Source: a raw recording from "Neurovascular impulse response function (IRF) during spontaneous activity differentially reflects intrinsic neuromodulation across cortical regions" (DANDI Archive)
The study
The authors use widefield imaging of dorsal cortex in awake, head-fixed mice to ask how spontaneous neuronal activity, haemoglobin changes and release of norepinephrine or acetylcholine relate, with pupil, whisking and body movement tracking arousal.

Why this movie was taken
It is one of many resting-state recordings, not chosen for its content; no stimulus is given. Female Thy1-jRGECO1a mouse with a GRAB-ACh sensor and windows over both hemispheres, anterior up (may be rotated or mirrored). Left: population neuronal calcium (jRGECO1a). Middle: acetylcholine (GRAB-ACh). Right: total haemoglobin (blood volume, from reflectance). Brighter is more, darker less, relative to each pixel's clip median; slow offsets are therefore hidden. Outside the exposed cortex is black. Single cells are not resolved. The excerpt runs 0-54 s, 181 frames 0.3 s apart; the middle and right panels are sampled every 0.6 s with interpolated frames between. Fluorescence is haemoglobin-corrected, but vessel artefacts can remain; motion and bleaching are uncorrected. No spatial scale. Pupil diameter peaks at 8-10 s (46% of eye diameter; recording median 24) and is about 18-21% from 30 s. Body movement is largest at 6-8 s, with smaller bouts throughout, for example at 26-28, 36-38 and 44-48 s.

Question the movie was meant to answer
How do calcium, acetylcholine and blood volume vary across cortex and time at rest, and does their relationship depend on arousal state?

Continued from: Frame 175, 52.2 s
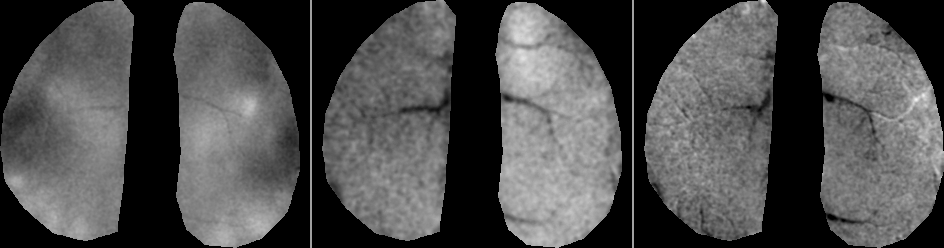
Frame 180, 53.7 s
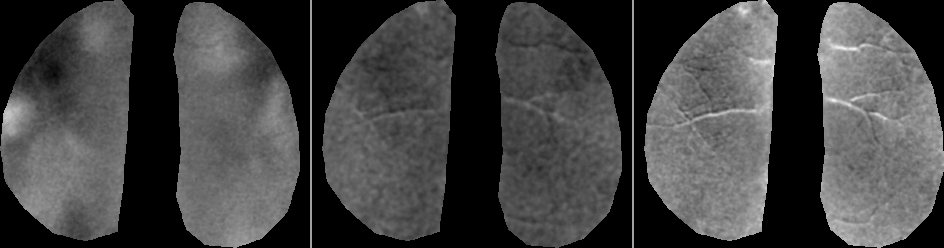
Acetylcholine drains away as the medial-posterior network lets go and lateral and frontal populations take over, the same swing seen near 18 and 21 s, now with the pupil small. The second hemisphere's lateral and posterolateral neurons fire at 52.5 s, but its posterolateral end is low by 52.8 s. Anterolateral cortex falls on both sides by 53.1-53.4 s, deepest in the first hemisphere. The first hemisphere's lateral edge, low at 53.1 s, fires strongly by 53.7 s beside that low patch, and weaker frontal foci appear on both sides. This could be release from inhibition or renewed sensory drive.

Acetylcholine is slightly above its median at 52.8 s, near it at 53.4 s and low by 53.7 s, including in tissue far from vessels, consistent with reduced release and clearance.

Blood volume rises within 0.6 s by 52.8 s as vessels flip from dark to bright, probably draining veins refilling or the brain resettling. It then falls back in parallel with acetylcholine, so a haemodynamic or motion contribution to that decline cannot be excluded.

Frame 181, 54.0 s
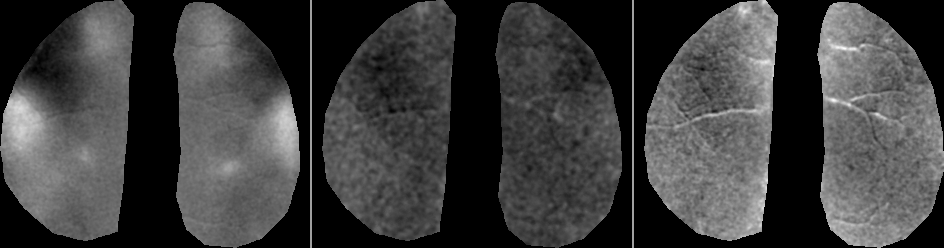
Lateral cortical neurons in both hemispheres are now recruited together, while the cortex just in front of them falls more deeply silent. The first hemisphere's lateral focus strengthens and spreads inward and backward, and within 0.3 s the second gains a matching one. Small paired foci also appear behind mid-cortex, and the weaker frontal activity persists. This mirror symmetry makes shared thalamic or callosal drive likelier than the release from one-sided inhibition I considered at 53.7 s; the sites are probably whisker or other lateral sensory cortex with linked association areas. The anterolateral lows widen on both sides, perhaps through inhibition around the active zone or withdrawn input.

Acetylcholine sinks a little further, again low during lateral firing with a small pupil. Its deepest patches overlap the calcium lows, and on the first side slightly lower blood volume too, so local release, crosstalk and haemodynamic residue cannot be separated.

Blood volume shows no lateral rise yet; any dilation to this burst would come after the excerpt ends.

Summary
Pyramidal neurons (calcium), basal forebrain cholinergic axons (acetylcholine) and cortical vessels (blood volume) vary on different scales. Neurons formed short-lived, often bilateral networks that could switch within 0.3 s. One covered medial mid-cortex and often the posterolateral ends; the other was lateral and anterolateral, probably whisker, orofacial or other sensory territory, and its lateral part was less symmetric.

Around the largest movement, acetylcholine rose broadly (by 4.8 s), calcium peaked at 7.8 s, and both declined, acetylcholine slightly later, to a trough at 10.8 s after the pupil peak. The networks then alternated (11-22 s). A near-global burst at 24.6-24.9 s preceded an acetylcholine peak at 25.8-26.4 s and paired medial bursts (26.1 and 27.6-27.9 s). With the pupil small, strong lateral bursts (32.4, 42.0 s), a brief widespread silence (39.6 s) and further medial bursts with acetylcholine pulses (30.3-30.6, 35.4, 45.0, 52.2 s) followed. Blood volume probably showed delayed dilation at 21.0, 33.6 and 39.6-40.8 s, but many of its fast changes lay in large medial veins that darkened during movement and refilled about 0.6 s later, as draining veins do at locomotion onset in other mice (PMC11931294), or reflected brain motion. The movie ended with paired lateral firing and low acetylcholine (54.0 s).

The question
Partly. Calcium varied locally and fastest. Acetylcholine varied more broadly over about a second and rose with medial activity (correlation about 0.7 after 11 s, best without lag). It showed little relation to lateral or anterolateral activity (about 0.2 and -0.1), so it was often low during lateral bursts without being inversely tied to them. Blood volume followed calcium only weakly, best anterolaterally after one to two seconds (correlation about 0.3).

Movement mattered more than pupil size here. In 2 s averages after 12 s, medial calcium and acetylcholine rose with body movement (0.8 and 0.7) but hardly or weakly with the pupil (0.1 and 0.3), and acetylcholine was below its median in six of seven near-still periods. Cholinergic axons follow both movement and pupil in other mice (PMC10238096). Whether the coupling itself changes with arousal is not settled: there was one large pupil episode, median scaling hides slow offsets, and motion and haemodynamic residue remain, with blood volume and acetylcholine partly in step at 11-24 s. Longer recordings with quantified lags are needed.

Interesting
1. Acetylcholine seems to track the medial network rather than total firing: the medial link survives when total calcium or blood volume is held constant, and total calcium adds almost nothing to it. Both may share movement drive. Moderately sure of the pattern, unsure of the cause. Test: regress acetylcholine on network activity with movement removed, use a ligand-insensitive GRAB-ACh mutant as control, and silence cholinergic neurons.

2. Medial and posterolateral, probably visual, cortex usually burst in the same frame, but in about a third of bursts the posterior part peaked 0.3-0.6 s later (11.1-11.4, 20.4-20.7, 36.9-37.5 s) and almost never earlier. This could be body-movement signals passing to sensory cortex, or a shared input with different delays. Weakly sure of the order. Test: faster imaging, area mapping and silencing of medial cortex.

3. Strongly low calcium sometimes borders an active lateral focus (19.8, 29.1 s), on both sides at 54.0 s. Yet equally deep lows were at least as common when no lateral focus was active, so the pairing may be coincidence rather than surround inhibition. Unsure. Test: image interneurons, record membrane potential across the border, and suppress parvalbumin or somatostatin cells.

